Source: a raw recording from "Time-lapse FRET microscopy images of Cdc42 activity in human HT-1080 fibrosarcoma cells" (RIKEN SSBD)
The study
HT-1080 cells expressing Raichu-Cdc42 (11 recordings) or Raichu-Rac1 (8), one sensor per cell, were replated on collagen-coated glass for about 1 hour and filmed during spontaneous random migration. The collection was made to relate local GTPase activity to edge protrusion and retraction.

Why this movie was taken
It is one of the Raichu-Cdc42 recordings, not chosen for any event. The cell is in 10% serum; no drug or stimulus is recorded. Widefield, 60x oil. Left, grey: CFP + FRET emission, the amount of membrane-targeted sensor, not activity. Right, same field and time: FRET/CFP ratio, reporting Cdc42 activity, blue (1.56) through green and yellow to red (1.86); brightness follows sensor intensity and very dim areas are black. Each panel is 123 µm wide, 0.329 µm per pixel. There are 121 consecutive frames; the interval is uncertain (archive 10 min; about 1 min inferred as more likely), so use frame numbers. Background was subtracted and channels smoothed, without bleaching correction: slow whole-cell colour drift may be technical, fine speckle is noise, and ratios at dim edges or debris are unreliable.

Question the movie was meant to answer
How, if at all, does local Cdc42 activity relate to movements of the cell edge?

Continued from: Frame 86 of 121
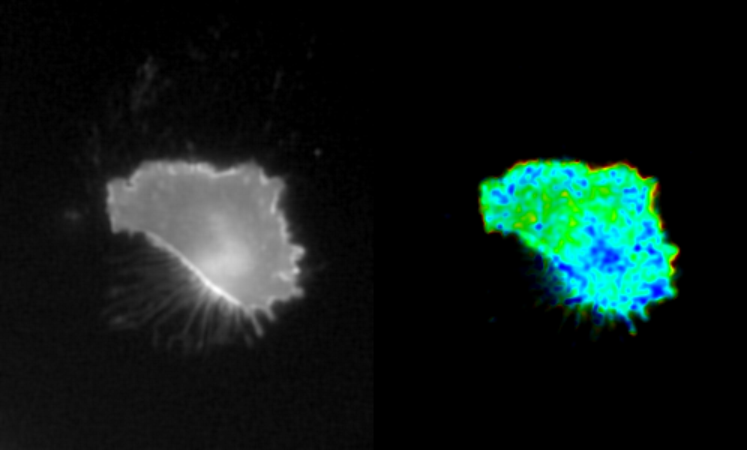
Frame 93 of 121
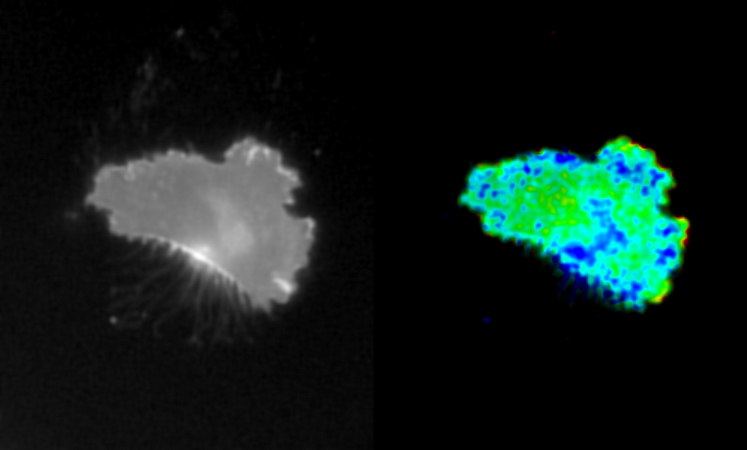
The cell is keeping the lower outer corner I flagged for withdrawal, while its broad upper front splits again; the prediction made at frame 86 largely fails. A thin spike beside the corner does withdraw by 88, but then the corner's tip becomes active at 88-89 and a small blunt lobe fills between its spikes by 91, gaining little ground. Activity fades at 92 and returns along the outer side at 93 beside a sensor-rich fold, probably a ruffle. Low activity therefore does not commit an edge to retraction; perhaps adhesions held long enough for GEF input to restart actin assembly.

The upper-outer lobe gains about 9 µm, mostly after 88, with an active but patchy rim and an increasingly low interior, leaving notches on both sides. The neighbouring upper margin gains about 4 µm, then stalls from 89 as its activity falls. The opposite end advances about 7 µm behind a moderately active rim that dims as the advance ends at 92-93, again linking a fading rim with stalling. The rear draws in about 5-8 µm near its middle, gathering low-activity, sensor-rich membrane.

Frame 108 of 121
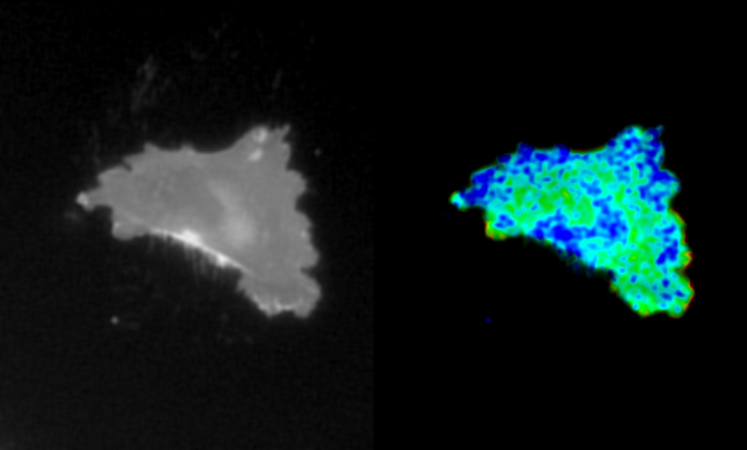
The cell is making the lower outer corner its main front while its upper lobes lose cohesion. The corner advances about 8-9 µm overall, but in steps: its Cdc42 activity is low at frame 101, an active rim returns by 103 together with an outer advance of about 4 µm and persists through 105, and by 108 it has swollen into a rounded, active lobe. This repeated recovery fits renewed GEF input restarting actin assembly on existing adhesions.

The upper-outer lobe still has an active rim at 95, then dims and sharpens into a low-activity horn that remains extended at 108. Its outer flank sends out a lobe of about 9 µm by 98. Its rim is active at 94-96, during most of the area it gains, then fades as it sharpens to a spike, which is mostly gone by 105. This is another burst that starts a lobe without securing it.

The opposite end narrows to a point; its active tip at 103 is lost by 105. The corner beside it flares at 101 and again at 108, each time bulging only 2-3 µm; the first bulge is lost within three frames as activity falls. The rear draws in about 5-6 µm, probably under myosin tension.

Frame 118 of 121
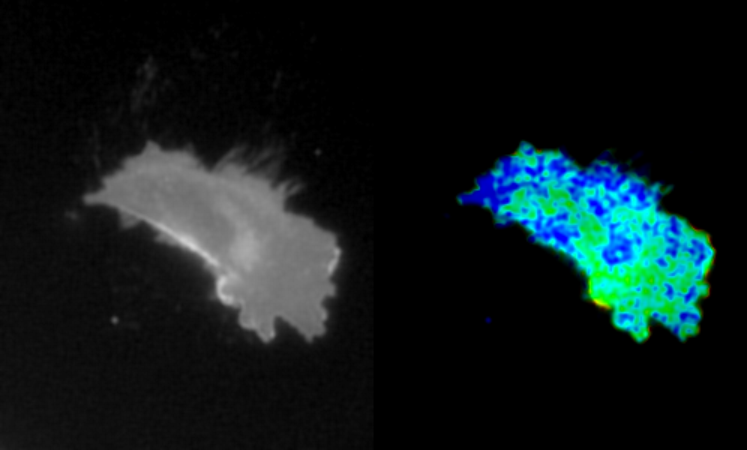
The cell is giving up its upper-outer horn and moving its weight toward the lower corner, now its main front. The horn, already low in Cdc42 activity at frame 108, narrows steadily from one side through 112; its tip then drops about 5 µm at 113, and the margin behind it recoils roughly 15 µm in all, leaving a fan of fibres. This repeats low activity before release, with adhesions probably setting the moment.

The lower corner rounds up behind an active rim by 110-111 and gains about 8 µm overall. A notch begins to split it at 113 while its activity is still high, and much of the rim dims only by 115, so falling Cdc42 does not explain the split. Its rear-facing side stays moderately active behind the edge, and its rim brightens at 117-118 as it bulges about 3-4 µm as a sensor-rich, probably ruffling lobe; here activation and growth rise together.

The upper margin near the opposite end makes one more brief lobe, about 3 µm behind an active rim at 110-112, lost by 113-114 as the rim fades. The active corner at the opposite end has withdrawn by 110, so activity did not secure it. Its neighbouring tip is now very low but has barely retracted.

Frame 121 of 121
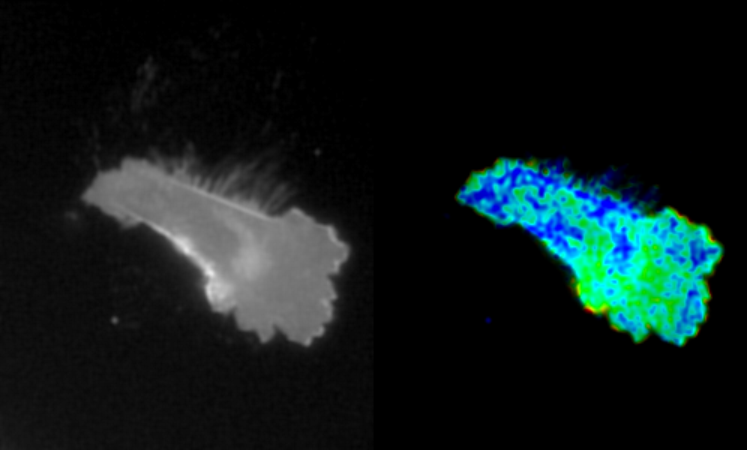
The cell ends the recording pulling its fibre-bearing upper margin into a straight, smooth rear while the lower corner remains its front. That margin already has mostly low Cdc42 activity at frame 118, then draws in about 8 µm by 121, leaving its fibres lengthened on the collagen. This gradual withdrawal fits myosin tension acting where protrusion is weak.

The ruffling lobe on the corner's other side gains about 5 µm with a persistently active rim, and the outer front advances about 3 µm. The notch partly fills, so the split I described at 118 has not progressed. The very low tip at the opposite end holds, becoming blunter as its activity partly recovers; low activity again fails to predict immediate retraction.

Across the movie, active rims usually go with advance, and sudden releases usually begin from rims that have just lost activity. On average, though, activity rises as an edge starts to move rather than well before it, and there are clear exceptions. Cdc42 probably helps sustain protrusion, while adhesion, tension and other actin regulators help decide when edges start and let go; these correlations cannot prove causation.

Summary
This HT-1080 cell crawls by balancing actin-driven protrusion, adhesion to collagen and probably myosin-driven retraction, and it changes direction repeatedly instead of keeping one front. Raichu-Cdc42 reports where GEFs outweigh GAPs. At frame 1 activity is concentrated along the scalloped margin. By frames 8-21 the cell has released its upper end and old flank, leaving retraction fibres, and built an active front on the side it once trailed. It turns back toward abandoned ground (21-26), starts competing lower lobes (28-49), and drops its upper tail in a sudden recoil of about 30 µm (52-53). The lower corner leads until about frame 60, then its lower side stalls and withdraws (61-72). Polarity reverses by 77, with a taut rear by 82. The upper lobes then spread and split, and by 108-121 the lower outer corner leads while the upper margin becomes a straight, fibre-bearing rear. The cell-wide ratio drifts down gradually from about frame 20 (1.73 to 1.64), perhaps from bleaching, so differences within a frame are safer than absolute values.

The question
Yes: local Cdc42 activity is clearly related to edge movement, but does not set it alone. Relative to the cell's own median, edges in the most active quarter went on to advance more than 1 µm over four frames in 65% of cases and to withdraw in 20%; for the least active quarter these were 10% and 66%. The order differs for gain and loss. Activity matches the movement just completed better than the next one (rank correlation 0.66 against 0.52, and the same order in two other Cdc42 cells), and where a still edge starts to protrude it rises on average as movement begins. Only some sites brighten first (28-35, 43-49). Loss leads more often: of 32 sudden releases, 24 began from a rim in the lowest quarter, mostly after a fall over the last one to three frames (12-15, 16-18, 19-22, 84-86), though some edges waited longer (46-53). Exceptions remain: a weakly active margin advances (23-30), low corners recover (86-91, 101-108), and at 79-82 the fall accompanies withdrawal. In PDGF-treated fibroblasts Cdc42 even stayed active during retraction [PMC4766498], so loss is not a universal step. Thinning could itself lower the ratio, the interval is uncertain and nothing was perturbed, so Cdc42 more likely sustains protrusion than times it, but cause is unproven.

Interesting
1. Short-lived active protrusions appear beside recoiled edges (9-12, 54-60, and a smaller one at 64-67). Lost tension might locally recruit a Cdc42 GEF: in fibroblasts, lowering contractility with a Rho-kinase inhibitor raised Cdc42 activity during protrusion [PMC4766498]. Recoil might instead simply free membrane and actin. Confidence is low to moderate, since some recoils lack a clear burst. Cut a tail by laser, with and without myosin inhibition, and measure the sensor beside the cut.

2. New lobes can become highly active yet soon withdraw (31-42, 77-86, 93-105), while another margin persists. Bursts may start lobes that need adhesion to survive, or fronts may compete for limited GEFs, Rac or actin. The pattern is fairly clear, its cause is not. Image paxillin with the sensor, and activate Cdc42 optogenetically at one or two sites.

3. The cell repeatedly advances over its own retraction fibres (12-26, 66-72). Other motile cells on patterned surfaces leave lasting footprints that steer them back over visited ground [PMC8257581], so leftover adhesive membrane may guide the return, but chance is plausible in so confined a path and confidence is low. Compare turning on fresh collagen and on fibre-marked tracks, including tracks left by other cells.

